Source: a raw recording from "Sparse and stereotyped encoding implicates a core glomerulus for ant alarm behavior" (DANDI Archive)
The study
The authors image odour-evoked calcium signals across the antennal lobe, the brain's first smell centre, in living clonal raider ants (Ooceraea biroi). They ask how alarm pheromones are represented across its glomeruli and how alike this is between individuals.

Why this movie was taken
It is one of many recordings in which different ants received alarm pheromones, general odorants or paraffin oil (negative control); this ant belongs to the unilateral alarm pheromone set. It was not selected for what it shows and may be uneventful. A transgenic worker, 91-98 days into adulthood, expresses GCaMP6s (brighter when calcium rises) in olfactory sensory neurons, whose axons end in the glomeruli. The right antennal lobe is imaged by two-photon microscopy; up is lateral, right is anterior, though the picture may be rotated or mirrored. The alarm pheromone 4-methyl-3-hexanol (3%) is given from 2.3 to 7.3 s. Left: fluorescence, dim planes brightened. Right: rise over the first two volumes, black 0% or less, white +266%; falls are not shown, and movement or depth drift can cause speckle, patches or bright edges. Each frame is a maximum projection of 8 of 33 planes (35-140 µm deep, 15 µm apart), so depths overlap. Sideways movement was corrected plane by plane. 40 frames, about 1.2 s apart, 0-47.18 s; 0.385 µm per pixel.

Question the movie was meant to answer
Does fluorescence change in the antennal lobe around the odour period, and if so where, when and for how long?

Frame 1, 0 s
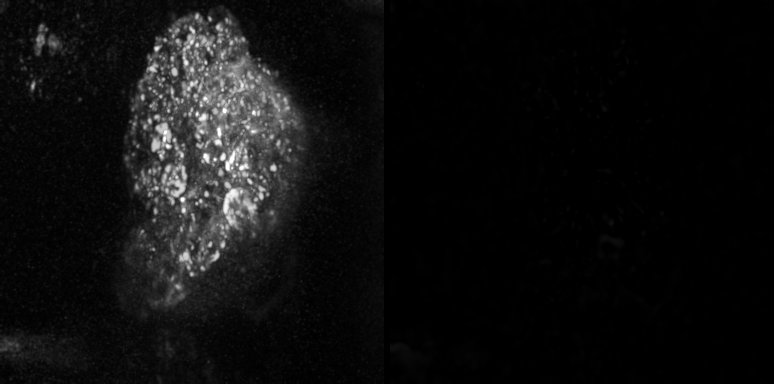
The antennal lobe is at rest before the odour arrives, with no glomerulus standing out as active. Olfactory sensory neurons in the antenna send their axons here, and in insects generally, those expressing the same receptor converge on one glomerulus, where they synapse onto projection neurons and local interneurons. Clonal raider ants have about 500 glomeruli, fitting their greatly expanded odorant receptor family. Because GCaMP6s sits in the sensory neurons, the signal reports calcium in their axons and terminals, the lobe's input, rather than the output of projection neurons.

Resting GCaMP6s fluorescence fills an elongated lobe crowded with small bright spots and a few larger, ring-like or clumped structures toward its medial half. These probably reflect dense terminals or high indicator content, since resting brightness alone does not measure firing, and glomeruli from different depths overlap here.

The change map is almost black apart from a faint ring in the medial part of the lobe. As this volume helps define the baseline, near-zero change is expected, and the ring may be slight spontaneous activity or drift. 4-Methyl-3-hexanol will test whether an alarm pheromone recruits a few glomeruli or many, and for how long.

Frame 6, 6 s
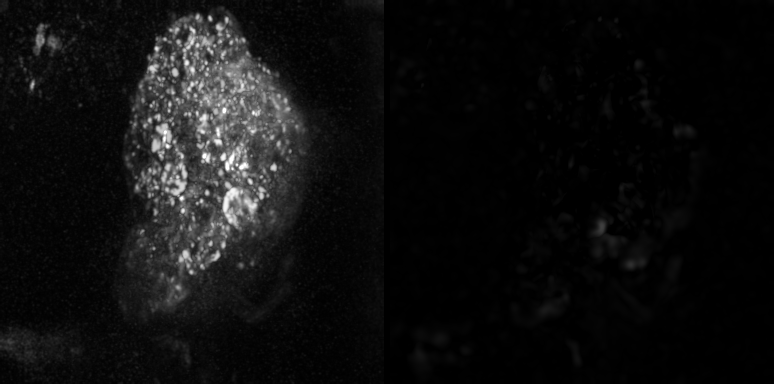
The sensory terminals have not produced a clear, sustained glomerular response, although the alarm pheromone has been on for nearly 4 s. A broad patch in the lateral, anterior part of the lobe begins to rise at about 2 s, near odour onset, peaks at 4 s and has gone by 6 s. Calcium entry into terminals of a few glomeruli could do this, with receptor adaptation or presynaptic inhibition ending it early, but its loss while odour continues equally suits a brief shift in depth.

Movement is a real concern, because a rod-like structure outside the lobe appears at 4 s and weak speckle spreads through the tissue at 5 s. Two or three small medial spots rise at 5 s and remain at 6 s, slightly weaker, beside the large ring-like structure. These are the better candidates for odour-driven input, but they are dim and lie near the lobe margin, where displacement mimics activity. Persistence beyond odour offset, then decay in place, would favour calcium.

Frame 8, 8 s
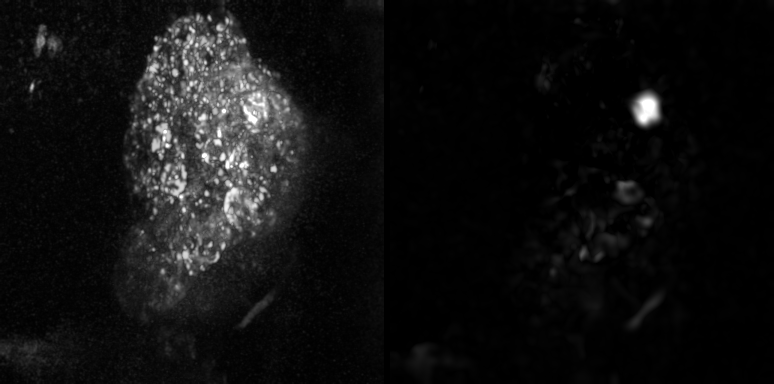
Sensory neurons feeding one glomerulus in the lateral, anterior part of the lobe have begun a strong calcium response. Its terminals are quiet at 6 s, rise clearly at 7 s and by 8 s form a clumped, sharply bounded structure, near the top of the +266% scale. Neighbouring terminals stay in place and nearly unchanged, so calcium entry through firing axons of probably one receptor type explains this better than drift.

The rise starts about 4 s after nominal odour onset and grows past its end. Slow odour arrival at the antenna, lingering pheromone and the slow kinetics of GCaMP6s could all contribute, so an off-response need not be assumed.

A weaker ring-shaped area closer to the middle of the lobe also rises at 7 s and persists, possibly a second glomerulus. The medial spots I favoured at 6 s have faded or changed shape, while the rod outside the lobe sharpens, so those spots now look more like movement.

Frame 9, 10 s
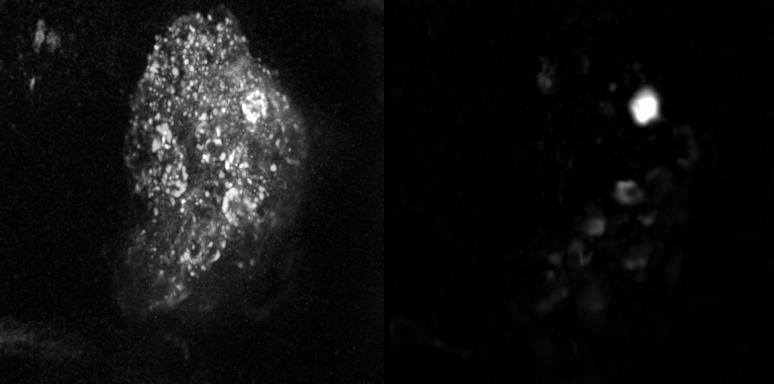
Calcium is still rising in the terminals of the lateral, anterior glomerulus more than 2 s after nominal odour offset. Its response fills the top of the map's scale, where clipping hides further growth, but its fluorescence is brighter than at 8 s and the response covers slightly more area, so input has not yet begun to wane. Lingering pheromone, continued receptor neuron firing and slow calcium clearance or GCaMP6s kinetics could all sustain it.

In the fluorescence, this glomerulus now looks like a lumpy bright rim around a somewhat dimmer, uneven interior. In honeybees, stained sensory axons end mainly in the outer part of a glomerulus [PMC4148592], so a shell of terminals is plausible, but the interior is far from empty.

The weaker ring nearer the middle of the lobe keeps its place and shape and is brighter, strengthening the case for a second responding glomerulus. Much fainter rises, under about 25%, have appeared at the lobe's posterior margin and in its medial end since 7-8 s; they may be weak inputs. A brighter patch medial to the ring is more doubtful, because the rod outside the lobe has vanished and other medial patches have changed shape, so the tissue has probably shifted in depth.

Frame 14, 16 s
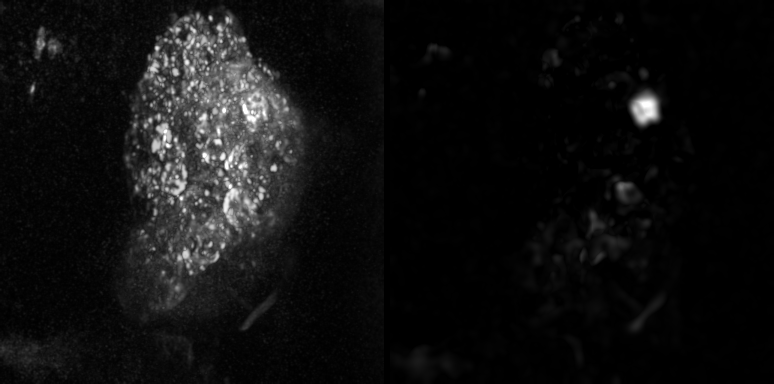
Calcium in the terminals of the lateral, anterior glomerulus has started to fall, slowly and in place. Its fluorescence peaks at about 11 s; the map stays almost fully saturated through 13 s, then dims until internal texture shows at 15-16 s. It is still far above baseline more than 8 s after nominal odour offset, so the decline is much slower than the rise. In other neurons GCaMP6s usually decays within a few seconds, so lingering pheromone or continued receptor neuron firing probably contributes, although slow calcium clearance after a strong load could also do so.

Decay without displacement supports a real calcium response over drift. The weaker ring nearer the middle of the lobe holds its place and shape and dims little, so a second, weaker glomerular input remains likely. The faint rises in the lobe's medial end also dim gradually whether the rod outside the lobe is visible or hidden, as weak calcium responses would. The brighter patch medial to the ring instead switches back and forth between two shapes while the rod comes and goes, which points to depth movement. No further glomerulus has clearly joined.

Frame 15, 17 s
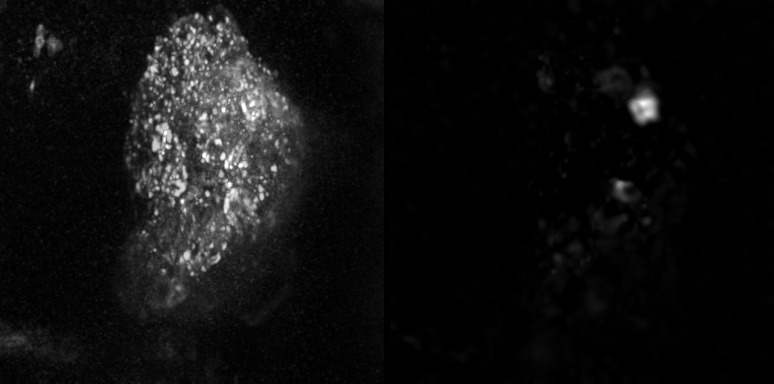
Calcium keeps draining slowly from the terminals of the lateral, anterior glomerulus, about 10 s after nominal odour offset. Its response dims further while keeping its outline and position, so the decline that began earlier continues without a sudden end to the input. Residual receptor neuron firing and slow calcium clearance both remain possible.

The second, weaker glomerulus still signals in the same place, but one side of its ring is now brighter and the rest fainter. This could be uneven calcium among its terminals, but a depth shift is also possible, because the rod outside the lobe disappears and the patch medial to the ring changes shape in the same volume. A faint, broad patch also appears just posterior and lateral to the strong glomerulus, on the same tissue that brightened briefly at 4 s, before the strong response began. Coming back with a shift, it is better explained by depth movement there than by a newly recruited glomerulus.

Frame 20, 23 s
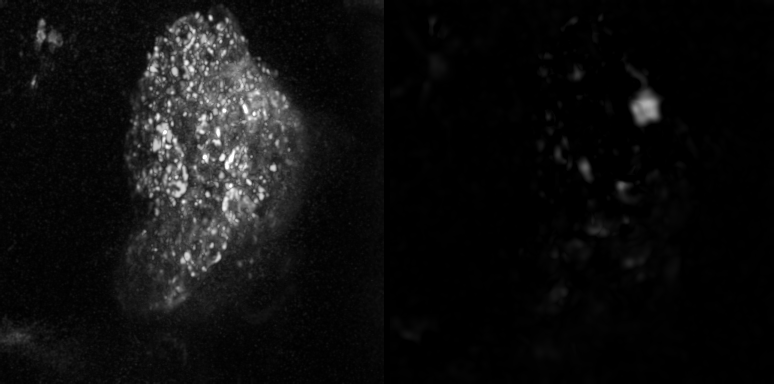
Calcium continues to drain from the terminals of the lateral, anterior glomerulus, which is still well above baseline about 16 s after nominal odour offset. Its response dims gradually while its lobed outline stays in place, so the input or its calcium load is winding down over tens of seconds. Such a gradual fall fits either waning receptor neuron firing as pheromone clears or slow calcium removal.

The second, weaker glomerulus is also fading: its ring has dropped to about half its peak, leaving one brighter side. That side has stayed brighter across several volumes, so uneven calcium among its terminals is now more plausible than I allowed at 17 s, although a lasting depth shift could do the same.

The patch posterior and lateral to the strong glomerulus vanishes by 19 s, so it was probably movement. A thin strand now runs laterally from the strong glomerulus, possibly its incoming axons; only a faint stub was there at 11-12 s. In the middle of the lobe, a small elongated spot about 5 µm long switches on within this one volume, in the fluorescence as well as the map. It may be spontaneous calcium in a few terminals or a bright structure moving into view; so late a start does not tie it to the odour.

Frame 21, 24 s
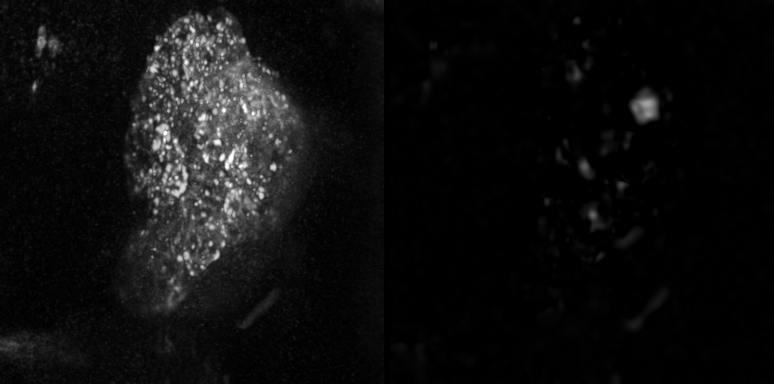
Calcium in the terminals of the lateral, anterior glomerulus stays well above baseline about 17 s after nominal odour offset. Its response keeps its position and lobed outline and dims by about a seventh in this volume, reaching roughly half of its clipped maximum, which fits continued slow calcium removal or waning receptor neuron firing. It persists while the tissue around it shifts, again arguing that it is not a product of movement.

The brighter side of the second, weaker glomerulus has shrunk to a few faint spots. Its input may be ending, but the drop comes as the rod outside the lobe returns and many small bright structures change shape, so a shift in depth could explain it. That also weakens the case I made at 23 s for uneven calcium among its terminals.

The strand lateral to the strong glomerulus disappears in the same volume, so it was probably movement rather than calcium in incoming axons. The small elongated spot in the middle of the lobe, in contrast, keeps its place and brightness through the shift, so a passing movement does not explain it. The other new medial patches are doubtful, and no further glomerulus has convincingly joined.

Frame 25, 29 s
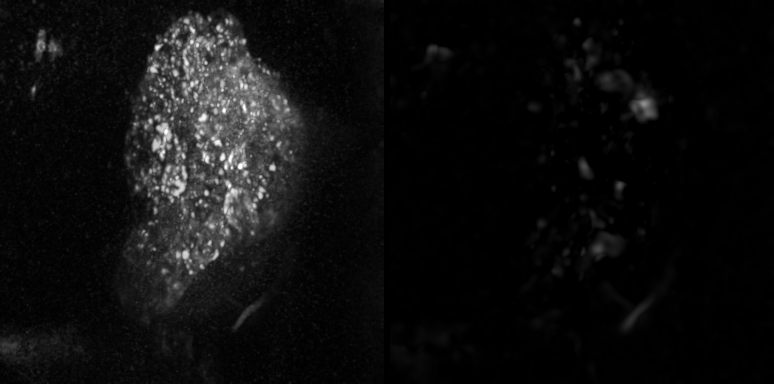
Calcium keeps draining slowly from the terminals of the lateral, anterior glomerulus, which is still above baseline about 22 s after nominal odour offset. Its response dims in place and its internal texture stands out more, with no abrupt end, so slow calcium removal and waning receptor neuron firing both remain possible.

The second, weaker glomerulus no longer forms a complete ring, but the side that stayed brighter is still lit as a small spot, so part of its response probably outlasts the rest. Lasting drift in depth could also keep that side bright.

A broad, faint patch appears posterior and lateral to the strong glomerulus at 25 s and persists to 29 s, where patches came and went at 4 and 17 s. It stays whether the rod outside the lobe is hidden or visible, so weak late or spontaneous input is possible, but its return at a site that brightened before the odour response favours slow depth drift. The small elongated spot that switched on at 23 s also holds its place and fades only slowly. A sudden rise and slow fall would fit a spontaneous calcium event in a few terminals, although a lasting shift is not excluded. The strand lateral to the strong glomerulus returns only at 25 s, when the rod vanishes, supporting movement.

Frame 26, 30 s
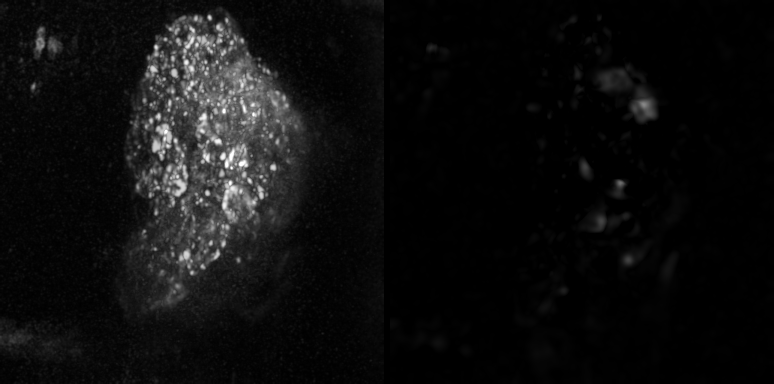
Calcium in the terminals of the lateral, anterior glomerulus is still above baseline about 23 s after nominal odour offset. Its response is at most slightly dimmer than a volume ago and keeps its position, outline and internal texture, so the slow clearance continues with no sign of new input.

Much of the rest of the lobe shows movement. The rod outside it vanishes, the ring-like structure in the medial half becomes clearer in the fluorescence, and the medial patches are replaced by others in different places, all within one volume. A swap this sudden and widespread fits a depth shift better than many glomeruli switching on and off together.

The faint patch posterior and lateral to the strong glomerulus survives this shift with a slightly altered shape, so rapid movement alone does not explain it. Weak late input or slow drift still could. The small elongated spot in the middle of the lobe also survives, slightly dimmer. The last bright side of the second glomerulus changes shape and strengthens a little during the shift, so its exact level cannot be read as calcium alone.

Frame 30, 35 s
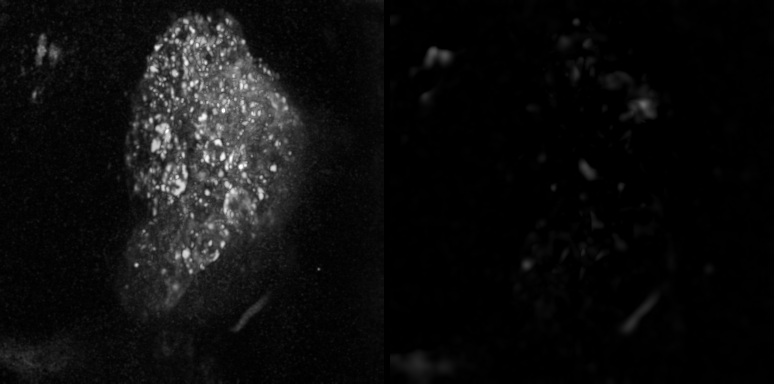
Calcium in the terminals of the lateral, anterior glomerulus has fallen to about a fifth of its clipped maximum but is still above baseline about 28 s after nominal odour offset. The response dims slowly and stays centred in the same place, which continues the gradual clearance. By 35 s its compact outline is ragged, with one brighter core. Calcium may be lingering in some terminals longer than others, but the rod outside the lobe returns sharply in that volume, so a depth shift could also have reshaped it.

The last bright side of the second glomerulus drops steeply at about 33-34 s and is barely visible by 35 s, so its response is probably over.

The faint patch posterior and lateral to the strong glomerulus weakens from about 33 s to a thin crescent. A weak late input that is ending would do this, as would drift reversing, so it remains unproven.

Most medial patches fade by 34 s, and different speckle appears at 35 s along with brightening of structures outside the lobe, as expected from movement. The small elongated spot in the middle of the lobe persists and continues its slow fade; its tilt changes at 35 s with the rod's return, which the shift explains. No new glomerulus has clearly joined.

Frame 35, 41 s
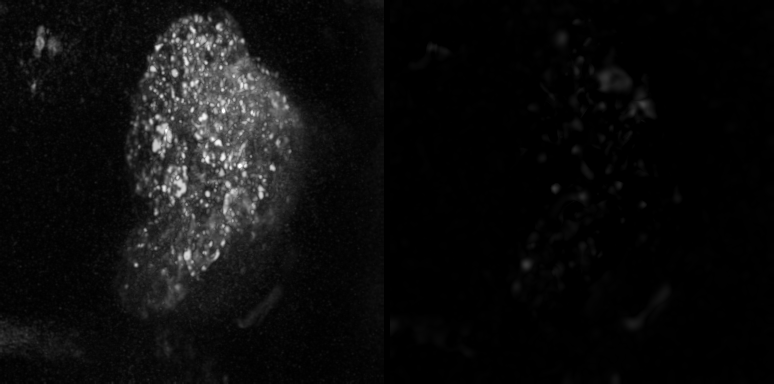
Calcium in the terminals of the lateral, anterior glomerulus is close to rest but still slightly elevated about 34 s after nominal odour offset. Its response dims in place to a small, ragged fan, with no rebound, so the slow clearance seen since about 11 s is nearly complete.

The patch posterior and lateral to it has not ended. It broadens from 36 s and by 40-41 s is a rounded, fairly well-bounded area about as bright as the fading glomerulus. It appears whether the rod outside the lobe is hidden (36, 38 s) or visible (39-41 s), so rapid movement alone does not explain it. It lies on the same tissue that brightened at 4 s, before the odour response, so slow drift bringing that tissue back into view is more likely than input to a neighbouring glomerulus, and so late a rise is hard to tie to the odour.

The small elongated spot in the middle of the lobe keeps fading in place, unevenly, to near background. Its abrupt start at 23 s and slow decline still fit a spontaneous calcium event as well as they fit a lasting shift.

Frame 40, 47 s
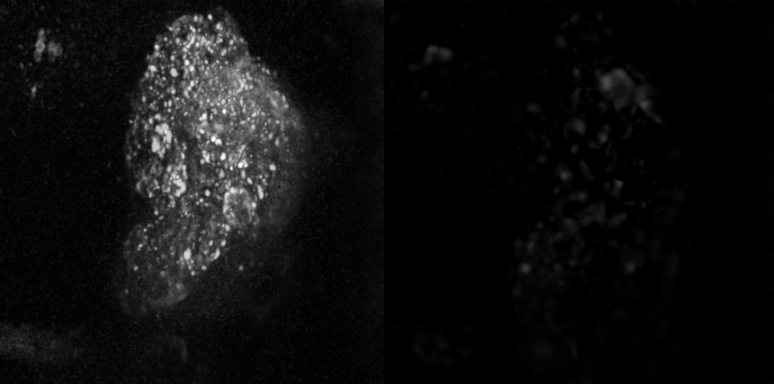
Calcium in the terminals of the lateral, anterior glomerulus is now almost back to rest, at about a tenth of its clipped maximum 40 s after nominal odour offset. Its remaining signal shrinks from a ragged fan to a thin wedge; a very small brightening at 46-47 s comes with a tissue shift and is not a convincing rebound. The fall is several times slower than the rise. Waning input and slow calcium clearance remain inseparable here.

The patch posterior and lateral to it is now the brighter of the two, but it dims at 45 s when the rod outside the lobe sharpens, then strengthens at 46-47 s as the rod fades. This, with lasting brightening of a structure outside the lobe and the same site having brightened at 4 s, makes drift in depth the likelier cause, though weak spontaneous input is not excluded. The medial ring-like structure also clears at 46-47 s, probably for the same reason.

Overall, the movie supports one strong, prolonged glomerular response, probably one weaker one, and possibly a few very faint ones, suggesting sparse recruitment in this ant.

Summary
Olfactory sensory neurons carry odour signals from the antenna to glomeruli, where they contact projection neurons and local interneurons. GCaMP6s here reports calcium in the sensory axons and terminals, the lobe's input. In insects generally, neurons sharing a receptor converge on one glomerulus, so a compact response probably reflects one receptor type.

The lobe is quiet at 0 s. A faint lateral patch that rises and falls between 2 and 6 s is probably movement, since the same tissue brightens again at 17 s and after 25 s. Terminals of one lateral, anterior glomerulus brighten at 7 s, reach the top of the scale by 8 s, peak near 11 s and stay close to saturation through 13 s. Their calcium drains in place, to half of the clipped maximum by about 24-25 s and about a tenth by 47 s. A weaker ring nearer the middle of the lobe rises at 7 s to about 70%, fades by half by 23 s, and leaves one side lit until about 33 s, probably a second glomerulus. A few very faint areas (under about 25%) at the posterior margin and medial end follow a similar course. Other medial patches mostly follow shifts in depth. Persistent pheromone, continued firing or slow calcium clearance could explain the long tail.

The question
Partly answered. Fluorescence clearly rises in one lateral, anterior glomerulus: quiet at 6 s, up at 7 s near the end of the odour, near saturation from about 8 to 13 s, and slightly elevated until 47 s. Its fixed position and smooth decay argue against movement. A second, weaker glomerulus probably responds from 7 s to about 30 s. A second recording of the same odour in this ant, and one in each of two other ants, show a strong response in a similar place beginning in the same volume, so it is repeatable. A recording of 12% 4-methyl-3-heptanol in this ant shows no comparable rise there, so odour onset alone does not produce it.

The count of responding glomeruli is uncertain, because only 8 of 33 planes are shown, falls are hidden and depth shifts mimic weak responses. Few responders would match a related study, where alarm pheromones activated only a small fraction of about 500 glomeruli [PMC11265976]. No paraffin oil trial was compared, so a vehicle effect is not formally excluded.

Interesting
1. The main response appears 4-5 s after nominal odour onset and outlasts offset by tens of seconds. The same late start in four recordings from three ants points to odour delivery more than to this ant's neurons; a related olfactometer had a 3 s delay [PMC11265976]. The long tail could be a lasting alarm signal or pheromone lingering at the antenna. Measuring odour delivery with a photoionisation detector and recording from the antenna would separate these.

2. At 10 s the responding glomerulus shows a lumpy bright rim around a somewhat dimmer interior. Sensory terminals may favour its outer part, as in honeybees [PMC4148592]. Confidence is low to moderate, since the repeat in this ant looks clumped with a bright centre and planes 15 µm apart are projected together. Fine z-stacks with sensory and projection neurons labelled separately would test it.

3. A small elongated spot in the middle of the lobe switches on within one volume at 23 s and fades over about 20 s. It could be spontaneous calcium in a few terminals, or a bright structure that moved into view; confidence is low. The broad patch posterior and lateral to the strong glomerulus, which outshines it at 47 s, is more likely drift. A calcium-insensitive reference label and odour-free recordings would decide.

